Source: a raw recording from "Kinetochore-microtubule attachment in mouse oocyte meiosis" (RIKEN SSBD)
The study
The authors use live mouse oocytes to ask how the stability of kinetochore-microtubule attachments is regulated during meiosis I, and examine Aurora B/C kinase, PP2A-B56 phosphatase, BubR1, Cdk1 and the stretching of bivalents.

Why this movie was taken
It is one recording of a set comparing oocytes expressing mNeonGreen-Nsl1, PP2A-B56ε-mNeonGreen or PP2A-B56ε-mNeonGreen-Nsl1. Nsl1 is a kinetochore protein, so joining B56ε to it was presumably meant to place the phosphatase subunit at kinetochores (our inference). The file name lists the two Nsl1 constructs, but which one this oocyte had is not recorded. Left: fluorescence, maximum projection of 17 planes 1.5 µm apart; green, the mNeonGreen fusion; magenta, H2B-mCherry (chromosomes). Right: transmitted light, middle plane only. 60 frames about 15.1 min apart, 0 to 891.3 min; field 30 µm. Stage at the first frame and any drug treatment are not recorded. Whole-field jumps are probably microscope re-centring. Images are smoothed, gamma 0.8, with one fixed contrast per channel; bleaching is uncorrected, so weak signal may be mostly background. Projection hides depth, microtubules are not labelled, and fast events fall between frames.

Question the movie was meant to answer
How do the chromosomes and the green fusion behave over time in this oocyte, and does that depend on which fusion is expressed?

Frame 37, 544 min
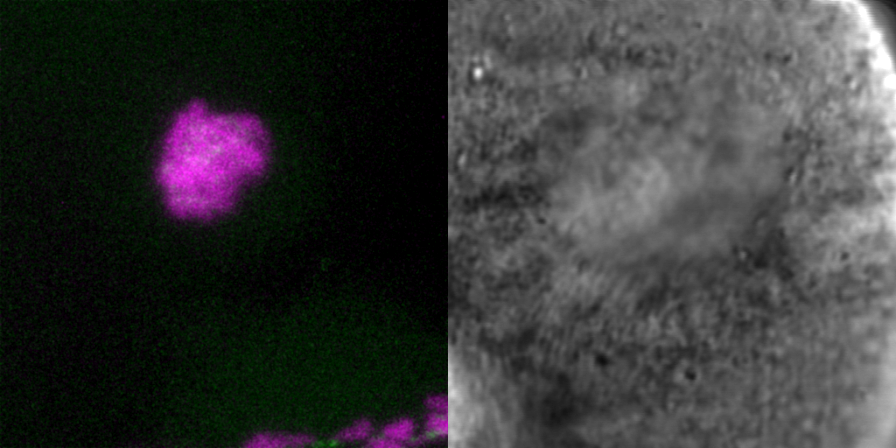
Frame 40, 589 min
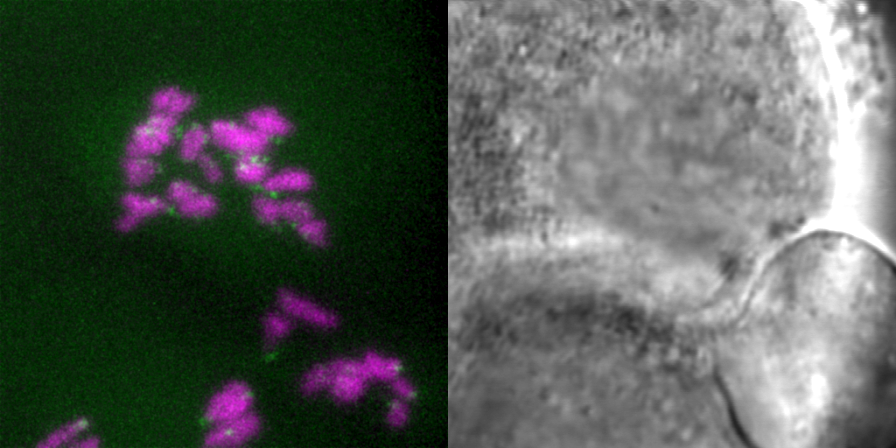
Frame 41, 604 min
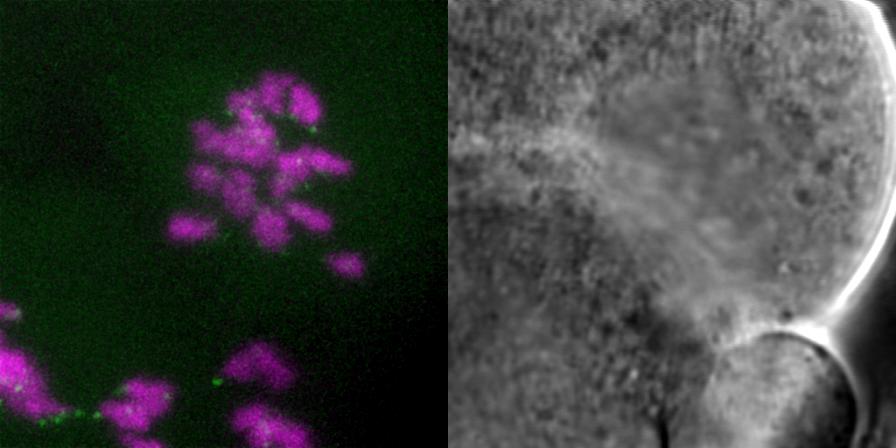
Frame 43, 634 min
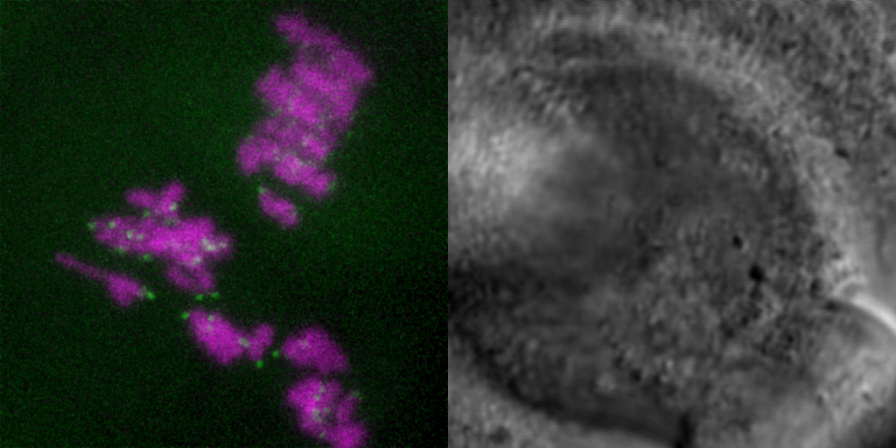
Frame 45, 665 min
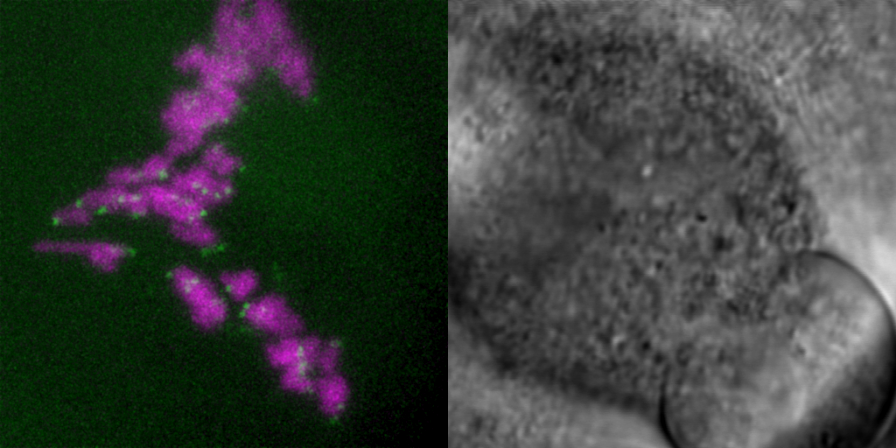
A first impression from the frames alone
The first division may fail or reverse, leaving both chromosome sets in one cytoplasm. Frames: a cleft lies between the sets at 529 min, and at 589-604 min a boundary crosses the field with a dim band in diffuse fusion signal at 589 min. The sets touch in projection from 665 min. A smooth rounded protrusion present to 695 min is absent at 710 min. From 725 min neither transmitted light nor the diffuse fusion signal shows a barrier between the sets, and both lie inside what looks like the same cell edge. Knowledge: mouse oocytes normally extrude a small polar body and abscission is durable. Inference: furrow regression or polar body re-absorption would make a diploid-equivalent egg with two chromosome sets of different state. Alternatives are a polar body overlying the oocyte, a moved imaging plane, or a protrusion that was only a bleb or droplet.

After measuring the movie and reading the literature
Apparent polar body re-absorption is probably overlap in projection
In one mouse oocyte the small sister cell (polar body) seems to merge back into the egg, but the measurements fit better with it overlapping the egg in a flattened image and then degenerating, although no membrane could be seen directly at the end.

The deciding test, a membrane marker or individual z-planes after 725 min, is not available, so separation of the two cells at the end is inferred and not seen. Everything below concerns one oocyte.

The first reader saw a cleft between the two chromosome sets, then no boundary, and proposed that the division reversed. The early part is right: a cleft is plain at frames 35-36 and 39-41, and a smooth bleb disappears between frames 47 and 48. It is also right that no transmitted-light boundary is resolved later: an automatic search that finds the polar body at frame 48 and round bodies in oocyte L15 finds none convincing in four late frames.

Projection could by itself produce the apparent merging. At 710 min, with the bleb gone, transmitted light shows a closed round body of about 14 µm radius. It contains the polar-body chromosomes and, in projection, 83% of the MII area that had been across the cleft. One frame later the plane has changed, and the outer edge fits radii mostly of 32-44 µm, the oocyte's own. Polar-body pieces then fade and return together (rho 0.97, 12 frames) while the MII set does not follow, as expected at another depth. One of three other movies, L15, shows a round polar body over the MII set.

The diffuse green signal does show a dark band, in 12 of 12 final frames on the polar-body side (0.52-0.64). Searched in all directions, the deepest trough points to the polar body in 6 of 6 frames, against 0.83-0.96 at the deepest in L4. Part of it is the spindle halo, so it is not proof of a membrane.

The sets also differ in state. Between 710 and 725 min both scorable polar-body groups lose their kinetochore spots almost completely, one with H2B edges just as sharp, while the MII set keeps 28-39. Polar-body pieces then hold nearly fixed spacing while MII moves 6.5 µm relative to them. The likely reading is a degenerating polar body; whether it died, lysed or left M phase is untested. PMC9337984 already states that the mouse first polar body degenerates soon after extrusion.

Fusion remains possible at about 8%, a lingering bridge at about 7%. No clear reversal is seen in 0 of 3 other movies, one of which cannot be followed to the end. The record and abstract do not mention the event; the paper itself was not available. This is best treated as a projection and focus effect plus ordinary polar-body decay.

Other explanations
1. Furrow regression or re-absorption into one cytoplasm (about 8%). For: no sharp or closed boundary after 725 min; abrupt change at 695-725 min. Against: a closed body at 710 min, after the bleb had gone; opposite kinetochore states and independent motion of the two sets; dark band. State difference alone is not proof, since damaged chromatin could stay inert in shared cytoplasm.
2. Incomplete abscission with a persistent bridge (about 7%). Not testable without a membrane marker.
3. Polar body lysed, so that its membrane is really gone but its remains lie outside the oocyte. Compatible with the best explanation and would explain the missing outline; not separable here from an intact dying polar body.
4. Bleb only a surface blister: likely true; the body is round in the same frame in which the bleb is gone.
5. Kinetochore spots vanish only through defocus. Against: piece A's H2B edges stay as sharp and the green ring stays visible. It could still hide spots on the out-of-stack smear, which was not scored.
6. Dark band only the spindle halo: partly true; a halo exists in L4, but its deepest trough there is 0.83 against 0.52-0.60 here.

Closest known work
PMC9337984 (opened, matching passage only): nearest. States that the mouse first polar body degenerates soon after extrusion. Same fate as inferred here. What this movie adds is only the timing in one oocyte of kinetochore-spot loss on polar-body chromosomes, with the cause untested.
PMC3179692 (opened, matching passage only): calls polar bodies designed for apoptosis; its focus is extrusion mechanics.
PMC3878103 and PMC10979585 (abstract openings only, checks, not opened): disturbing MKlp2 or KIFC3 affects polar-body extrusion; perturbed cytokinesis, unlike this case.
PMC10654508 (abstract opening only, a check, not opened): meiotic midbody in mouse oocytes.
No paper found describes the proposed reversal; the search covered titles and abstracts of open papers only.

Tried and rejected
Circle fits of the green edge before frame 49 were unstable and are not used. Contrast maps and the closed-circle search of transmitted light did not find a polar-body outline after frame 48; this null counts against an intact polar body in that plane, since the search found frame 48 and bodies in L15. It also returned weak spurious circles (rim fraction 0.78-0.84) in frames with no such body. Metaphase I frames 27 and 30 were too near the display floor to act as a halo control. Raw spot counts on cluster B first seemed to contradict kinetochore loss; masking the ring removed them. Relative positions of polar-body pieces changed between frames 48 and 49, so rigidity is claimed only for 49-60. MII spot counts (28-39) would fit one set of about 20 dyads, but overlap makes this weak.

